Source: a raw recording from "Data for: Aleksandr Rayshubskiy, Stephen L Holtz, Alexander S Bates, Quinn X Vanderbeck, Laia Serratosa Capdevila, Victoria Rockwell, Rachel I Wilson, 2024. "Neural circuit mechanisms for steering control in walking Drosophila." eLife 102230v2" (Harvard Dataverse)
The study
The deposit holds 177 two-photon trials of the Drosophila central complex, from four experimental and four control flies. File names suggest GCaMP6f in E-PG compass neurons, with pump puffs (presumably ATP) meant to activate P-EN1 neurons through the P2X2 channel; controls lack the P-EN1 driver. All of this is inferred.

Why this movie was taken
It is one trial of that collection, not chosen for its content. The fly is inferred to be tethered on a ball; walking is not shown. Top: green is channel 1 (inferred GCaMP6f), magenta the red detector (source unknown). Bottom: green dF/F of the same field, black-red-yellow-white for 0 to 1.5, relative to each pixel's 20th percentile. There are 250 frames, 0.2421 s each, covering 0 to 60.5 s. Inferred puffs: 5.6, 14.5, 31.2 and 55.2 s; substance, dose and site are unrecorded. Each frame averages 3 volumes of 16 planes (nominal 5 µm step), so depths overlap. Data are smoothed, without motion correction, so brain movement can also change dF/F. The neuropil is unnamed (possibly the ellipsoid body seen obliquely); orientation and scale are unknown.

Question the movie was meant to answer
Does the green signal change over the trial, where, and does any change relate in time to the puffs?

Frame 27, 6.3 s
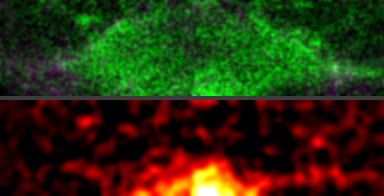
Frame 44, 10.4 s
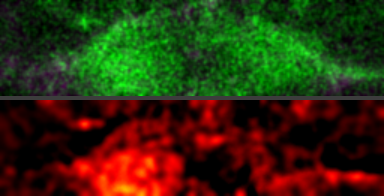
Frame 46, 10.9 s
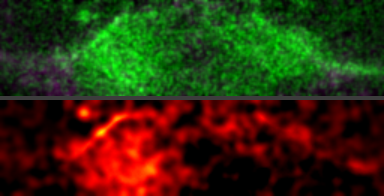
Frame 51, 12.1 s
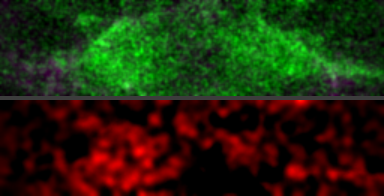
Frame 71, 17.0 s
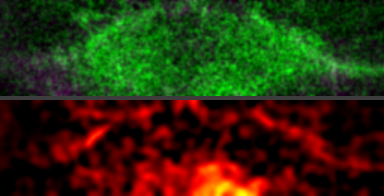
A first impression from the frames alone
A second, focal site lights up with each puff-linked response. A compact spot on the strand-side shoulder brightens with the low-middle response after all four inferred puffs. It is faint at 6.3 s, small but sharp at 15.6 s, and strong at 32.8 to 34.5 s and 56.9 to 57.8 s, with raw GCaMP brighter in the later pair. At 15.6, 32.8 and 34.5 s the opposite border shows no matching bright line, so a shared tissue shift does not easily explain it. The notes recognised it only for the third and fourth responses. In known anatomy, each E-PG has a single neurite linking its wedge to the bridge, so the spot could be the bundled neurites of the driven cells. It could also be a separate arbor, or calcium entry in neurites near the puff site. It seems weaker or harder to separate from movement in the unprompted surges (38.9, 41.5 s). If so, it might be a mark of puff-evoked rather than spontaneous firing.

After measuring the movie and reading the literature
Nerve-fibre spot lights up with compass activity
A small bright spot beside the fly's compass ring brightens when one part of the ring is active, in this fly after puffs and in most unprompted surges, so it is probably where fibres of those same cells gather.

Two things could not be tested: no cell can be traced, because planes are averaged, and responses above 0.8 dF/F occurred only after puffs. Cell identity and destination are therefore inference.

E-PG compass neurons carry a bump of calcium activity around the ellipsoid body and also send processes to the bridge and gall. The source paper puffed ATP onto P-EN1 dendrites in the bridge to make the bump jump. The first reader saw a spot, away from the responding wedges, brighten after each puff, and wondered whether it marks evoked firing.

The spot is real: a compact structure in the registered mean image. The brain moves by up to about 6 pixels, which makes the bright border lines. After registration, with displacement regressed out, the spot still follows the low-middle wedges (r 0.83), and motion explains 3% of its variance. A position chosen in one half of the movie predicts the other (0.84, 0.62). Smoothing and depth averaging could merge fibres at different depths into one spot; they would not create its timing.

It does not need a puff. In fly 23 it rose in 4 of 4 puff-linked and 3 of 4 other surges, against an 11% chance rate; puff 1 and 38.7 s are marginal, 50.8 s fails, and the three positives lie within 10.2 s of a puff. In control fly 01, which lacks the P-EN1 driver, 12 of 12 surges raised a similar spot. Evidence the other way: in fly 22 it rose in 4 of 4 puff responses but 0 of 4 smaller later surges; in fly 17 non-puff correlation is weaker; and the puff term in fly 23 is positive in every fit though its interval spans zero. A small puff-related addition is possible.

Which wedge is active matters more. The spot follows wedges right of centre; the two weaker responses were centred further left (197, 196 v 215, 219).

Seed maps show a curved band joining spot, strand and bottom neuropil. Right-side sites repeated in 3 of 5 movies opened, with held-out r 0.48 to 0.94; one movie was too dim and one showed only bands.

The best reading is that neurites of those wedges' E-PG cells gather at the shoulder, probably towards the gall. In the passages read, the paper analyses ellipsoid-body sectors and does not mention this structure. E-PG calcium in the gall on P-EN activation was already known, so this is a new instance of an expected thing. A hint that left wedges follow left sites is weak.

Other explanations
1. Tissue movement or focus change: about 3%. It makes the bright border lines (21.9, 31.1, 55.4 s), but motion-partialled r is 0.83 and spot-dy r -0.15. Focus change was not measured directly.
2. Puff-specific calcium entry or firing as the cause: about 5%. Against: 3 of 4 non-puff surges in fly 23, 12 of 12 in a fly lacking the P-EN1 driver, and a pipette placed in the bridge with dye confined there. A small puff-related addition on top of the shared signal: about 15%; fits lean this way without reaching significance.
3. Optical spill-over: about 2%. The right core between spot and wedge does not follow (r -0.21).
4. Separate terminal or side arbor rather than a bundle: about 20%; depth averaging cannot separate them.
5. Another 60D05-labelled cell type: about 8%.

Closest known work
Nearest: PMC5440168 (Turner-Evans 2017), opened at 'gall' passages. Same: E-PG calcium imaged outside the ellipsoid body (in the gall) on P-EN activation. Differs: dissected brain, optogenetics, gall terminals. Left as new: only that a site at the ellipsoid-body shoulder follows particular wedges in a living fly, with and without puffs.
PMC6283239 (Wolff and Rubin 2018), passages: E-PG projection to bridge, wedge and dorsal or ventral gall; anatomy.
PMC9477501 (Hulse 2021), passages: wedge-to-bridge map and gall connectivity; anatomy.
PMC10881393, opened: no 'gall' passage.
PMC12279373, the source, opened: same preparation, spot not described in passages read.

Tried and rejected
Puff-specificity by matching and regression: no significant effect, but every estimate leans positive. Motion as cause: left and right registrations agree (r 0.95 vertical, 0.81 horizontal). Regions in other movies were first picked from the correlation maps, which is circular; replaced by split-half selection, which held up on the right. A left mirror site for the low-middle wedges in fly 23 is weak (held-out 0.36, 0.31, against 0.84, 0.62 on the right), and absent in flies 01 and 22 (-0.18 to 0.01). Non-negative fit on the bottom profile raises R2 from 0.68 to 0.76. fly03 and fly19_11 do not count as negatives.

